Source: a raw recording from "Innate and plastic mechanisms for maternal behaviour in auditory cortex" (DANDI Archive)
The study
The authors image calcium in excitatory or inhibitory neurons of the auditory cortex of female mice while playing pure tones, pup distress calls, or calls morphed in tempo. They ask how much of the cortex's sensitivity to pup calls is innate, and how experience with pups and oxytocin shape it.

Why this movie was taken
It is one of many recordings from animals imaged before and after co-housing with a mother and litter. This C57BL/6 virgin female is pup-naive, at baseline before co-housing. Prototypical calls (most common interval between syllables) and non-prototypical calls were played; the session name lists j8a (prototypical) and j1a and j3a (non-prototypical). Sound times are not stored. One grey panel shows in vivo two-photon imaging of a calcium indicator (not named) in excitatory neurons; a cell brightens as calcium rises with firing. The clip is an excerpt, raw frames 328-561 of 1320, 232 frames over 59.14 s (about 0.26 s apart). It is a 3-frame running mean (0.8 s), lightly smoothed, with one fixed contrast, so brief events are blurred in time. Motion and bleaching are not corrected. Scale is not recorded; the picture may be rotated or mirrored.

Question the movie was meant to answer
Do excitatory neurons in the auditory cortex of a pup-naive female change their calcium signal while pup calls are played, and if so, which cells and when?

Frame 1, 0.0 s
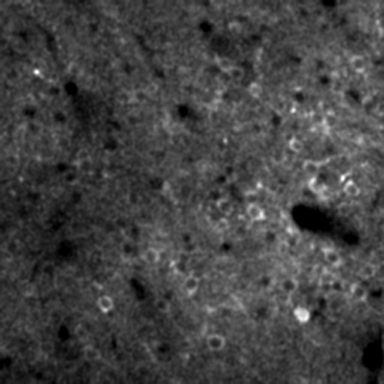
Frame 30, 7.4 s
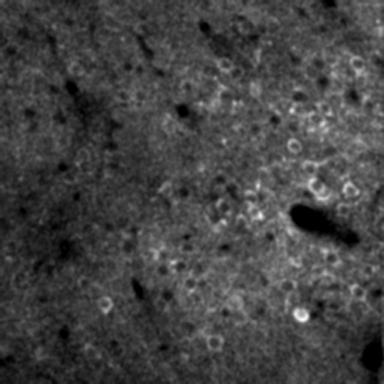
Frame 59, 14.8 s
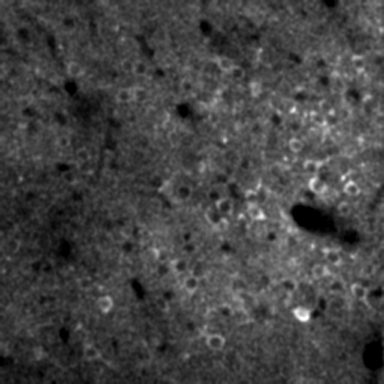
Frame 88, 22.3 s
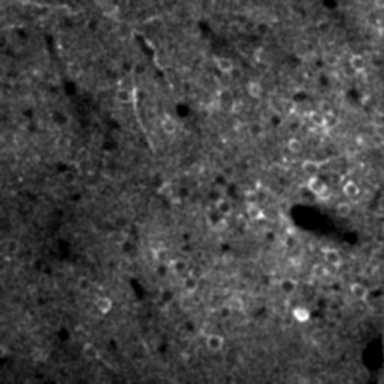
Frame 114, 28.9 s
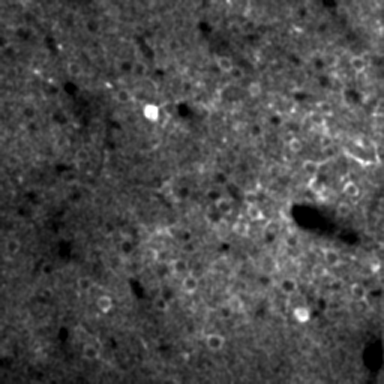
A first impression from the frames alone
One punctum lights on four successive ~10 s marks, so it is a candidate single-process sound responder. Seen in frames: a punctum at the same tissue position is bright at 0.0 s, at 8.7-10.0 s, at about 19.2 s (one of the puncta in my notes) and at 28.9-30.2 s, and is absent or faint between. Earlier notes treated these as separate puncta. The spacing matches the ~10 s spacing of the neuropil rises at 9.2, 19.2 and 29.2 s, and the 0.0 s brightness fits the tail of an event just before the clip. It is not clear at about 39-40 s, and after 48.9 s the plane has shifted, so about four of six expected times are supported. Inference: it may be a dendritic segment or axonal swelling that reports the scheduled input more reliably than most somata.

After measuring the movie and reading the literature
Neurite spot flashes, but not reliably on schedule
A tiny spot on a nerve-cell process flashed strongly three times, roughly ten seconds apart, but against a schedule taken from a second recording it hit only two of four marks, and in that second recording it hit none of five.

What the claim needs first: the true sound times and the full 1320 frames. Neither is available here, and the substitutes that could be run went against it. With marks taken only from the sister recording of the same plane, P1 flashes at 2 of the 4 marks inside this clip, which circular shifts equal or beat 23% of the time. In that sister recording P1 flashes at 0 of 5.

What is seen is a real, sparse signal. In this pup-naive female's auditory cortex a small spot on a thin process, faintly visible at rest, brightens strongly at 0.0, 9.5 and 29.4 s (z 6.3, 6.9, 8.5), while its ring changes much less and the image shifts by 0.6 px or less. The first of these begins before the clip. The first reader's fourth flash, at 19.2 s, is mainly a neighbouring spot about 17 px away; P1 itself rises only to z 3.0, like its off-mark rise at 32.3 s (z 2.9). At about 39 s P1 does not flash. Later marks are lost to drift.

A rhythm does exist in the field. Whole-field brightness carries a period of about 40 frames (10.24 s) beyond phase-randomised surrogates in both same-plane recordings (p 0.002 each), with fold peaks one frame apart. That it is the sound is inference. Individual objects follow it poorly: after removal of correlated duplicates, 0 of 181 hit three or more of the independent marks. My earlier, favourable population and P1 tests chose their marks from this clip and are withdrawn.

Could processing have made it? The 3-frame mean cannot create separate flashes ten seconds apart, but it widens them to about 0.8 s, hides onset order and can dilute brief events, so a miss is slightly less certain. Saturation clips the 29.4 s peak (8 pixels). Excerpting matters more: it cuts the first event and leaves four testable marks from a 33-cycle recording. Small axial movement is unmeasured.

Cause is untested: a call-selective or occasional sound response, spontaneous activity and state-linked activity all remain. Whether the two spots share a process is also untested (r 0.52, falling to 0.28 without the 29.4 s event).

Nearest opened paper: PMC5928246, which already shows spontaneous and sound-evoked transients in auditory cortex dendrites and spines. The source paper could not be opened. Nothing beyond one more sighting is left as new; reliability greater than somata is not supported.

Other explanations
(1) Occasional or call-selective response to the scheduled event, about 35%. For: its two largest fully seen peaks fall at the independent marks and the field shows the 40-frame rhythm. Against: 2 of 4 (p 0.23), 0 of 5 in the sister recording. The sister recording held prototypical calls only, so preference for another call is possible but untestable without the sound log. The more reliable-than-somata version is unsupported. (2) Movement or brain-state activity: included in the 55%. Shifts were 0.6 px or less at 0-29.4 s, but behaviour was not recorded, so state is untested. (3) Focus, neuropil or bleed artefact making the spot flash, about 10%. Against: ring rises far less than P1, and at 19.2 s the profile dips to 31-36 between P2 and P1 before rising to 64. Small axial movement was not measured. (4) P1 and P2 on one process: faint bridging spots and r 0.52, but only r 0.28 without the 29.4 s event; identity is untested.

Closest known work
Nearest, PMC5928246 (passages opened): spontaneous local and sound-evoked calcium transients in dendrites and single spines of mouse auditory cortex neurons, including three consecutive sound trials for spines. Same: small process-level calcium events in auditory cortex. Differs: single labelled neurons, 40-200 Hz imaging, known sound times. What is left as new is only that such flashes are visible in this pup-naive field; no new response property is established. PMC5614559 (passages opened): tone responses of individual thalamocortical boutons; differs in axon source, anaesthesia and pure tones. PMC9233502 (passages opened): auditory-evoked calcium in tuft and basal dendrites; differs in anaesthesia and fear learning. PMC8387235 (passages opened): pup-call responses in virgin auditory cortex by units and photometry; no processes. PMC12685297 (not opened, abstract only): repeated sounds recruit varying ensembles.

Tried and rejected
Missing tests that cannot be run here: folding all 1320 raw frames, and alignment to the sound log. Tests that went against timing: independent marks, 2 of 4, p 0.23; sister recording, 0 of 5; deduplicated population, 0 of 181 objects at 3 or more marks (null mean 0.098). My first analysis gave P1 p 0.0002-0.0004 and 2 objects at 3 marks against 0.15 expected; it used marks chosen from this clip, including 0.0 s, and did not remove duplicates, so I no longer rely on it. Zero phase shift between the two recordings' global folds ranked second of 40 (r 0.53; best shift one frame). In rec_15980845, windows 5 frames after the marks hold more multi-hit objects than the marks do. Two of the three other movies do not peak near 40 frames (rec_15980863 at 48, rec_15980976 at 60); rec_15981132 has a secondary peak at 40 (0.27) below 54 (0.31). A first peak finder misplaced P1 and was dropped. A check ended in a script error after its period scan; the rest was redone in a check.

